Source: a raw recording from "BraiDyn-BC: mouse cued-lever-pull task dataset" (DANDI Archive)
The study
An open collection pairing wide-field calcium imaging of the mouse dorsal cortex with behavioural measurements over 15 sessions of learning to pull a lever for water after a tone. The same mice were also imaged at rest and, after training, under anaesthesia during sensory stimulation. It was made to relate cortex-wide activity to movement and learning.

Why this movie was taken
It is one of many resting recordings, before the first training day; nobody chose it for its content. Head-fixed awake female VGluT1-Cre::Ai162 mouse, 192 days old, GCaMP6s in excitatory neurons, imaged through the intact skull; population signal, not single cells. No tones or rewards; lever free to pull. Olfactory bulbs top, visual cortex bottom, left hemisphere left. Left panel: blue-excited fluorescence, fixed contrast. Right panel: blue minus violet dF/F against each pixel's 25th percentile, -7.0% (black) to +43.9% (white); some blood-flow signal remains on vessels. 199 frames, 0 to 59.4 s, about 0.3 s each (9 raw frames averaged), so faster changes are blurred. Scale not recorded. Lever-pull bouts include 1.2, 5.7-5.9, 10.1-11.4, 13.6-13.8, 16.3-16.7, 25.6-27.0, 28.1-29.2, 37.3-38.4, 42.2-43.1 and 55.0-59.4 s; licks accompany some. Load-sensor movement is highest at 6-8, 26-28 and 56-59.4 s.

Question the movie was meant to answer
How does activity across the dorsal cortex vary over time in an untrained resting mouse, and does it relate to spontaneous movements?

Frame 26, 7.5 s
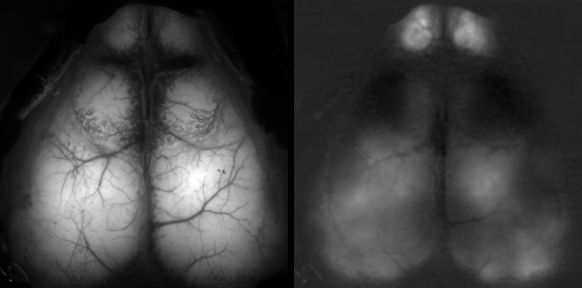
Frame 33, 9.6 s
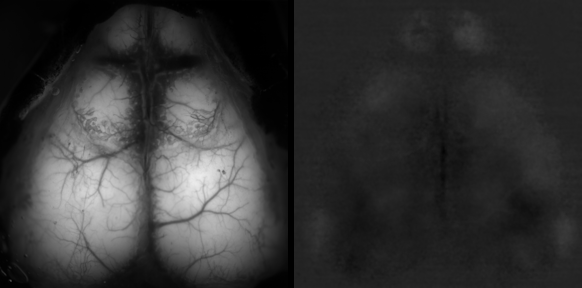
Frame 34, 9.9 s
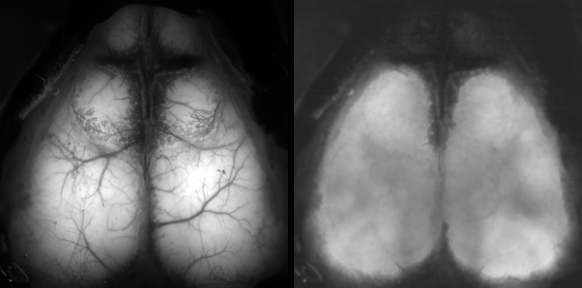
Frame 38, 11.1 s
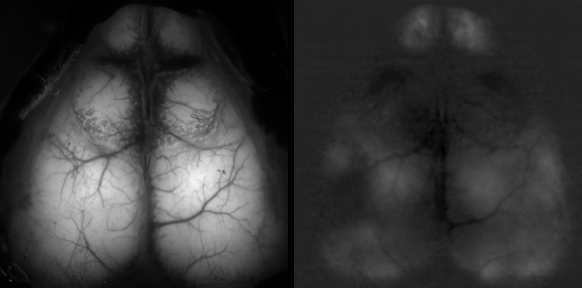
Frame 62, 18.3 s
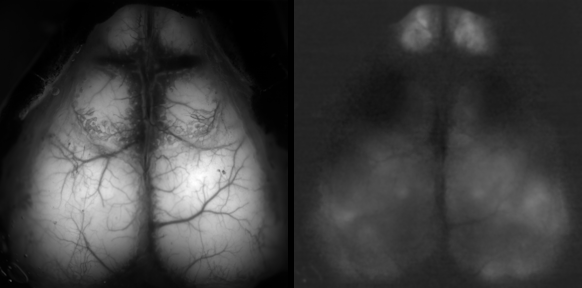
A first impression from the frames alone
Bursts come in doublets about 2.4-2.7 s apart, and the events without a pull are second members. From the noted times, 1.2/3.9, 18.6/21.0 and 31.5/34.2 s form three pairs with nearly the same spacing, each with a sensorimotor trough between members. The first of each pair falls at a pull, while 3.9 and 34.2 s, two of the three bursts without a recorded pull, are second members. The bulbs fall or dip at the first members (already falling at 1.2; clear dips at 18.6 and 31.5 s) but not at 21.0 or 34.2 s. A broad trough follows each second member (4.8-5.4, 21.9-22.2, 35.1-35.7 s). Inference: the second burst may be a rebound from post-burst suppression and not a new motor or arousal event, which would explain why a surge can occur without movement. Three pairs are few, and 9.9, 40.5 and 54.9 s have no such partner.

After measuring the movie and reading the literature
Cortex-wide bursts are real; rebound pairing is not shown
In one minute of rest, one mouse's whole cortical surface lit up in nine short bursts, seven of them at the start of a lever pull, but the three apparent pairs about 2.5 seconds apart are no more than chance clustering could give, and a rebound is not shown.

First, what could not be tested: the rest of the ten-minute session, a second resting movie of this mouse, and video of its face and body. The doublet claim needs these.

Seen: every few seconds the dorsal cortex of this mouse brightens on both sides within a 0.3-s frame and fades in under a second. Nine of nine listed bursts are real, 12-28% in the cortex mean, present in raw blue and nearly absent from the implied violet reference. Three of eight intervals are 2.4-2.7 s.

The doublet reading does not survive its tests. Random events give three intervals in some two-frame window in 19-25% of simulations; only if that window had been named beforehand is it unusual (0.02-0.05). A fixed peak rule adds a burst at 16.5 s, making one pair a run of three. In the same mouse's 820 movie one of seven intervals fits, and none in 824 or three other mice; this is weak, since one or none of seven has a 19% chance even at the main movie's rate.

The rebound reading fares no better. Troughs are as deep after second members as after first, and no third burst follows. Of three pull-free bursts, two are second members, expected 18% of the time. In 820 a pull-free burst is a first member, and in a 1.5-s pair the second carries the pull. Two results lean towards the reader: four of twelve deep troughs against none of eight shallow ones led to a burst at 2-3 s (p=0.12), and bulb dips were larger at first members (p=0.10, three against three). Neither is established, and neither is independent of the pairs.

The boldest claim I keep covers this movie alone: seven of nine bursts fall at a pull onset, against under two expected. It is not general. In 820 it is three of eight and in 824 one of two, neither significant, and nine of sixteen pull onsets here had no burst. Nor do the pull times explain the pairs: bursts drawn from them give three such intervals 6% of the time. So spacing compatible with chance is my account, at about 65%; the cause of the bursts is untested.

Averaging nine raw frames cannot make the bursts or the pairs, but it widens bursts, rounds intervals to 0.3 s and hides whether burst or pull came first. The 59-s excerpt can make chance pairs look like a rule. Blue-minus-violet subtraction cannot explain bursts seen in raw blue, though small troughs and bulb dips could be affected.

Nearest paper opened is PMC5604087, whose interictal-like events share size, rate and spread; the data authors report none. Nothing new is left established.

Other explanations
1. Rebound after suppression, about 10%. For: 4 of 12 bursts with a deep trough were followed by a burst at 2-3 s, against 0 of 8 with shallow ones, Fisher p=0.12, exploratory, and 3 of the 4 are the pairs that prompted the idea; the fixed-window interval p of 0.02-0.05; bulb trend p=0.10. Against: 8 of 12 deep troughs led nowhere in that window; seconds have equally deep troughs with no third burst; 1 of 3 seconds has its own pull; in 820 the 37.8 s first member is pull-free and in the 1.5-s pair 27.9/29.4 s the second is pull-locked.
2. Intrinsic cortical events with a refractory time, including interictal-like events of GCaMP6 mice, about 23%. For: 9 in 59.4 s (0.15 Hz), over 10% in amplitude, bilateral; 6 of 9 share one fronto-lateral map (correlations 0.77-0.96); poor pull coupling in 820. Fits the description in PMC5604087. Against: data authors state no such events; 3 of 9 maps differ (9.9, 34.2, 54.9 s); strong pull coupling in main; width not testable at 0.3 s averaging.
3. Optical, vessel or subtraction artefact for the bursts, about 2%.

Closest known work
Nearest: PMC5604087 (opened, passages). Same: large, brief, bilateral antero-lateral events, 0.1-0.5 Hz, refractory 0.5-1 s. Different: other GCaMP lines (Ai162 not seen in what I read), no 2.5-s doublet or rebound seen. PMC9671502 (opened, passages): slow oscillations tied to self-initiated lever pulls, which its authors say are likely enforced by repeated recent pulls; different: trained, rewarded task. PMC13326863 (opened, passages): brief spontaneous whisk and whole-body twitches without locomotion, a possible unseen trigger. PMC12307678 (opened): source. Left as new: nothing established; the doublet timing is the only part not found in print and it is not distinguishable from chance here. PMC13738511, PMC9722264 and PMC6510533 were seen in searches only.

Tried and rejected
Autocorrelation, event-triggered average and interval simulation: no general 2.5-s rhythm. Movement-timing null: does not explain pairs better than plain chance, so my first account, that pairs arise because pulls bunch, was withdrawn. Pull coupling as a general rule for this mouse: withdrawn, since 820 and 824 do not confirm it. Trough depth as predictor: p=0.12. Map similarity as a mark of second members: 3.9 and 21.0 s resemble firsts, 34.2 s does not. Looser peak rule: median peak interval 2.7 s in main and 820, but 2.1-4.5 s in the others.

